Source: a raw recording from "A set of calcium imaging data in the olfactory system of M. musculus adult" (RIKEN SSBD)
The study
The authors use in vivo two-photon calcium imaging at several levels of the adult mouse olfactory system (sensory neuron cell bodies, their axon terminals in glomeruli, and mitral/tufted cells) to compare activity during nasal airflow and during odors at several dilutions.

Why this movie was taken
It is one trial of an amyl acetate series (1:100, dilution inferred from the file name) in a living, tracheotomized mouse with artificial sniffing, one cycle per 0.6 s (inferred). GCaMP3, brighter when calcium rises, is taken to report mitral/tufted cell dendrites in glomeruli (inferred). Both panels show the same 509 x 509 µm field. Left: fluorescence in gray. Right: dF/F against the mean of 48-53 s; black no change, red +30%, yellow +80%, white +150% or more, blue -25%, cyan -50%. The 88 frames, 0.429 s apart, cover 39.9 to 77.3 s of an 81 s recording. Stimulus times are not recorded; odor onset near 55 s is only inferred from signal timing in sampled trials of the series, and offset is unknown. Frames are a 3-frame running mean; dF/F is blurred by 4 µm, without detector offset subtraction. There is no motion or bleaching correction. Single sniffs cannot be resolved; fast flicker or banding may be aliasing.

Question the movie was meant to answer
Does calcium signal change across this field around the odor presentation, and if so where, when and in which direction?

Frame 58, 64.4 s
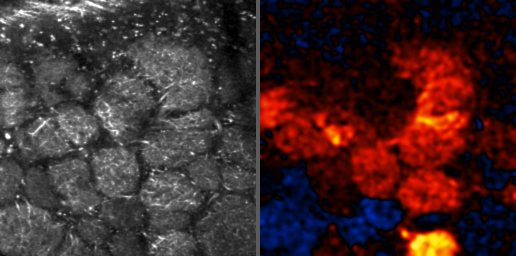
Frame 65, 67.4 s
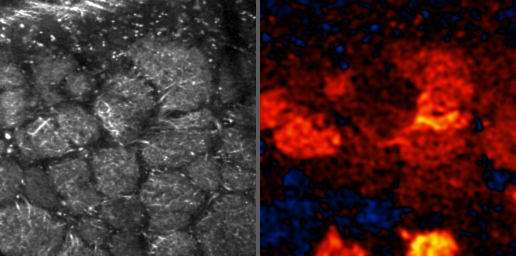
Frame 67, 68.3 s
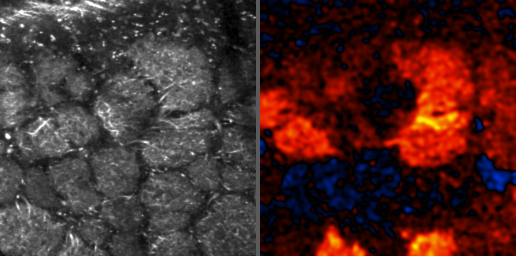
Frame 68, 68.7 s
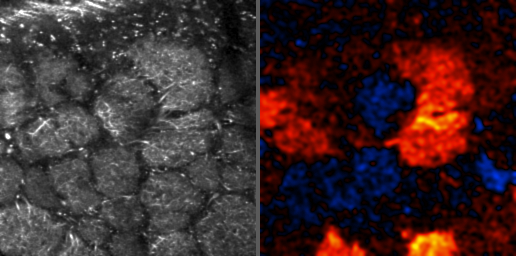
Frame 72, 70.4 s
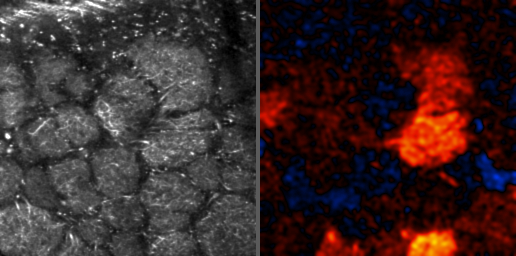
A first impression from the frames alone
Second, oppositely signed response about 12 s after onset: weakly driven tufts jump as sustained tufts collapse. Frames: at 67.4-68.3 s the straight-thread glomerulus reaches about +30% and the deep-edge group about +40%, above anything they showed on the plateau. In the same images the central glomerulus, its lateral neighbour and the large glomerulus between the elongated and deep-edge tufts lose their rise. The gains then fade: the straight-thread tuft is almost at baseline by 70.4 s, and the deep-edge group is still about +18% then and visible until about 73 s. The notes report the same switch in two repeat trials. Established knowledge: tufts can show off responses or rebound after inhibition. Inference: these glomeruli probably receive both excitation and inhibition from this odor, and the net excitation appears only when inhibition stops. A sensory off response or a pressure step at valve closure would look the same.

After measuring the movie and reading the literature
A few glomeruli brighten as the odor response ends
About 12 seconds after a smell response began in one mouse brain field, 7 of 17 measured areas faded while one clearly, and two or so more weakly, lit up briefly, in all three repeats; whether the smell stopped then was not recorded.

What the claim lacks comes first. No valve trace, blank trial, other odor duration, sensory-axon recording or inhibitor was available, so neither odor offset nor release from inhibition is shown. The straight-thread half is also weaker than reported: its jump beats its own earlier fluctuations in only 2 of 3 trials.

What is seen: about 12 s after the response begins, the pattern in this field changes hands. Of 17 hand-placed areas, 7 fall in all three trials. Three rise in all three: the deep-edge group, a small area at (77,83), and a suppressed bottom-left glomerulus that mainly returns toward baseline. The deep-edge group is at or just below baseline until about 60 s, creeps to about +0.1, then jumps to +0.63-0.74 and decays over 2.0-2.5 s. The straight tuft goes from +0.25-0.30 to +0.43-0.45 and is nearly back to baseline by 70.4 s. Central, lateral and large glomeruli fall to about baseline together with these rises; half-times are 67.1-67.8 s. Off-step maps correlate at 0.91-0.92 between trials.

Drift is at most 0.2 px, no frames repeat and the rising areas are unsaturated. The 3-frame running mean blurs the steps but cannot create opposite steps with glomerular outlines; it does prevent ordering rise and fall. The jump is in the gray panel, so the dF/F display did not make it.

Odor offset is the most likely event (about 0.8). A fixed delay from onset remains possible: trial 5 is late at the switch, but it is late at onset too. Masking by inhibition is my leading mechanism (about 0.45). The deep-edge ramp, and small overshoots in previously suppressed areas, fit it. Against it, deep-edge suppression is only 0-5%, the straight tuft is not clearly suppressed, and another area, (20,190), stays suppressed with no off rise. M/T suppression is usually accompanied by reduced glutamate, so any masking may be sensory. The area that fires at both edges suits a concentration window or a pressure step; the deep-edge and straight tufts, silent at onset, suit neither well, and onset transients do not predict off steps (r = -0.07).

The kind of event is known. The nearest paper opened, PMC13066794, reports nearly exclusive, anticorrelated ON and OFF sets of mouse M/T glomeruli; PMC8474650 lists ON+OFF and OFF-only glomeruli; PMC3578271 shows interneuron OFF responses to isoamyl acetate that track duration. What is left is one repeatable example in one field. The source paper was not found, so it may already plot these traces.

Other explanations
Mechanism rivals: (1) Excitation over a limited effective concentration, crossed on both pulse edges: about 0.25. For: (77,83) fires at both edges. Against: deep-edge and straight have no onset transient, and on and off maps do not correlate (r = -0.07).
(2) Sensory OFF input or post-inhibitory rebound: about 0.15. The small overshoots fit; no axon data.
(3) Pressure or flow step at valve closure: about 0.1. Against: straight and deep-edge show no rise at onset. (77,83), which fires at both, fits it. No blank trial, so not excluded.
Event rivals: (4) A fixed circuit delay of about 12 s from onset, not offset: about 0.15. Trial t5 is late at the switch by 0.17-0.69 s, but also late at onset by 0.09-0.73 s. A fixed delay therefore predicts the same shift, and this timing does not separate the two. Simultaneous collapse of driven glomeruli favours offset.
(5) Motion, saturation, display, aliasing or running mean: under 0.03 for deep-edge; higher for the straight tuft in t4, whose step does not beat its plateau fluctuation.

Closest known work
Nearest: PMC13066794 (opened). Two-photon imaging of mitral/tufted dendrites in mouse glomeruli, 5 s odors; ON and OFF sets nearly exclusive and anticorrelated. Same: level, kind of method, opposite-signed switch at offset. Differs: GCaMP6f, known stimulus times, population vectors. What is left as new is only this example: one field, amyl acetate, artificial sniffing and a tracheotomized mouse (inferred), with a slow ramp before the jump.
PMC8474650 (opened): mitral/tufted glomeruli with ON+OFF (28/500) and OFF-only (2/500) measurements. Same response classes; an adaptation study.
PMC3578271 (opened): juxtaglomerular cells with OFF responses to isoamyl acetate that follow odor duration, and rebound after inhibition in 4/7. Different cell class.
PMC11908152 (opened): M/T glomeruli that rise then fall with concentration, modelled by interglomerular inhibition; no offset in the passages read.
PMC8059884 (opened): M/T suppression nearly always accompanied by glutamate suppression; weighs against assuming lateral inhibition.
PMC3610170 (opened): apparent offset responses from sniff bursts in awake mice.
PMC5719977 (opened): no OFF responses found in the passages read.

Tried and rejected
Motion, duplicate frames, saturation: not the cause. Averaging and excerpting: the 3-frame mean blurs a step over about 3 frames and lowers brief peaks; it cannot make opposite, glomerulus-shaped steps, but it prevents ordering rise and fall. The dF/F ratio could not make it either: the jump is in the gray panel. Undersampled sniffs make the traces flicker and weaken the straight-tuft case. The excerpt (39.9-77.3 s) cuts off the last seconds.
Onset transient predicting the off step: no (r = -0.07). Early plateau predicting it: r = -0.41, but driven glomeruli have more to lose, so not independent evidence.
Corrected from my first draft: I said suppressed glomeruli did not overshoot; some do slightly. I used t5's later switch as evidence for an external event; its onset is also later, so it is not evidence against a fixed delay.
Other results against one uniform switch: the elongated glomerulus stays up at +0.56 to +0.64 afterwards, and the bottom one stays at +0.71 to +0.76 after falling. A rising patch at the dark upper-right edge was not interpreted.

